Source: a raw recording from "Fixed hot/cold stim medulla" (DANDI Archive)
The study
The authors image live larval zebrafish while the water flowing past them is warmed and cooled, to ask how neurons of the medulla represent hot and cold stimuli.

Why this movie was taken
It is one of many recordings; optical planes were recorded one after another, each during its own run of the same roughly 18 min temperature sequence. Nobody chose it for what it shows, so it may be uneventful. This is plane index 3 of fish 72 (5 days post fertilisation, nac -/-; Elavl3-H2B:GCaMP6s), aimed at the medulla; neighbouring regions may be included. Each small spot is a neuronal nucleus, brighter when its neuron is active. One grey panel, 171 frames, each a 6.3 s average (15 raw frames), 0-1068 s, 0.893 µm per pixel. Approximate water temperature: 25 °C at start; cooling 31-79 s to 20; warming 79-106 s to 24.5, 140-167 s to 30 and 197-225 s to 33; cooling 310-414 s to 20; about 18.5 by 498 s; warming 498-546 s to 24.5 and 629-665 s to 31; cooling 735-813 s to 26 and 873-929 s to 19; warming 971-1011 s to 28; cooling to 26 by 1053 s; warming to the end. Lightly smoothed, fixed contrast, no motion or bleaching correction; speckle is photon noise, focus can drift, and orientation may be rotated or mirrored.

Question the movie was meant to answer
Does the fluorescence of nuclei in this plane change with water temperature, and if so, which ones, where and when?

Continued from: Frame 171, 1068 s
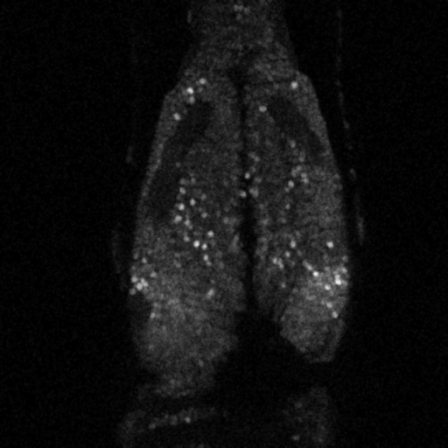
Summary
The larval hindbrain receives thermal input, probably by way of trigeminal and other somatosensory neurons, and can turn it into swimming. Nuclear GCaMP6s reports the resulting activity slowly. Cooling repeatedly recruited neurons of both broad-end lateral fields: by 38-75 s, from about 346 s, more weakly by 785 s, and again at 892-924 s. The leading field rose to roughly 30-40 bright nuclei in each of the three deep coolings. Activity outlasted fast cooling, still dense at 490 and 967 s, then fell soon after rewarming (503-509 and 980 s). The response was broad: at matched depth, nuclei of the inner columns and medial hindbrain also had nearly twice their contrast in cold.

Outer groups beside the narrow-end neuropil built up slowly during warmth (220-314 and 716-766 s) and peaked after cooling had begun. Small lateral-edge groups lit early in warming at 151, 201, 641-647 and 1061-1068 s. Medial neurons flared during warming at 101, 220, 660 and 999 s; at 101 and 999 s the flares were brief and accompanied tissue movement. The tissue was displaced with temperature, which changed the sampled cells throughout.

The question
Yes for cold, less surely for warmth. Fluorescence changes with temperature most visibly in the broad-end lateral fields. Where the same depth was sampled, their nuclei were about twice as bright near 19 °C (440-459 and 936-955 s) as at about 25 °C (848-867 s). Two other planes of this fish also brightened in every deep cooling, so refocusing alone cannot explain it. Direction matters: at 20 °C the leading field had 26 bright nuclei on cooling (69 s) but 11 on rewarming (509 s), at similar depth. Whether this is thermal coding is unresolved. Cooling larvae to 11 °C raised hindbrain calcium broadly, after about half a minute (PMC8996001), so a direct effect of cold on neurons or indicator is possible.

Warm-linked activity in the outer, edge and medial groups is less certain. The tissue outline shrinks on warming and expands on cooling in all three planes examined of this fish, but not in the plane examined from another fish, so displacement is tied to temperature here and can mimic a response. Motion-corrected traces of identified nuclei are needed.

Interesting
1. The second lateral field lights late, near 22-23 °C, in three coolings, and hardly at all when fast cooling stops at 26 °C. It may contain neurons needing colder water, or tilt may sample different cells. Low to moderate confidence. Volumetric imaging with graded cold steps, repeated in several fish, would separate these.

2. The outer groups brighten over tens of seconds of warmth and are strongest some 15-40 s after cooling begins. They could integrate heat, respond to its withdrawal, or reflect arousal. Moderate confidence in the repeated build-up, low in its cause. Varying hold duration while recording tail movement would test these, with neutral arousing stimuli as a control.

3. Medial neurons flare at 101 and 999 s with or just after nuclear stretching, then dim within one 6-s step, while mean tissue fluorescence rises by a fifth to two fifths. In the neighbouring plane the same sequence follows movement at 132 s, in steady water, and again at 634 s. Moderate confidence that these are movement-linked bursts rather than a heat response; refocusing may enlarge them. Tail video with fast volumetric imaging and an activity-independent nuclear label could decide; paralysis with fictive-swim recording would remove muscle-driven movement.

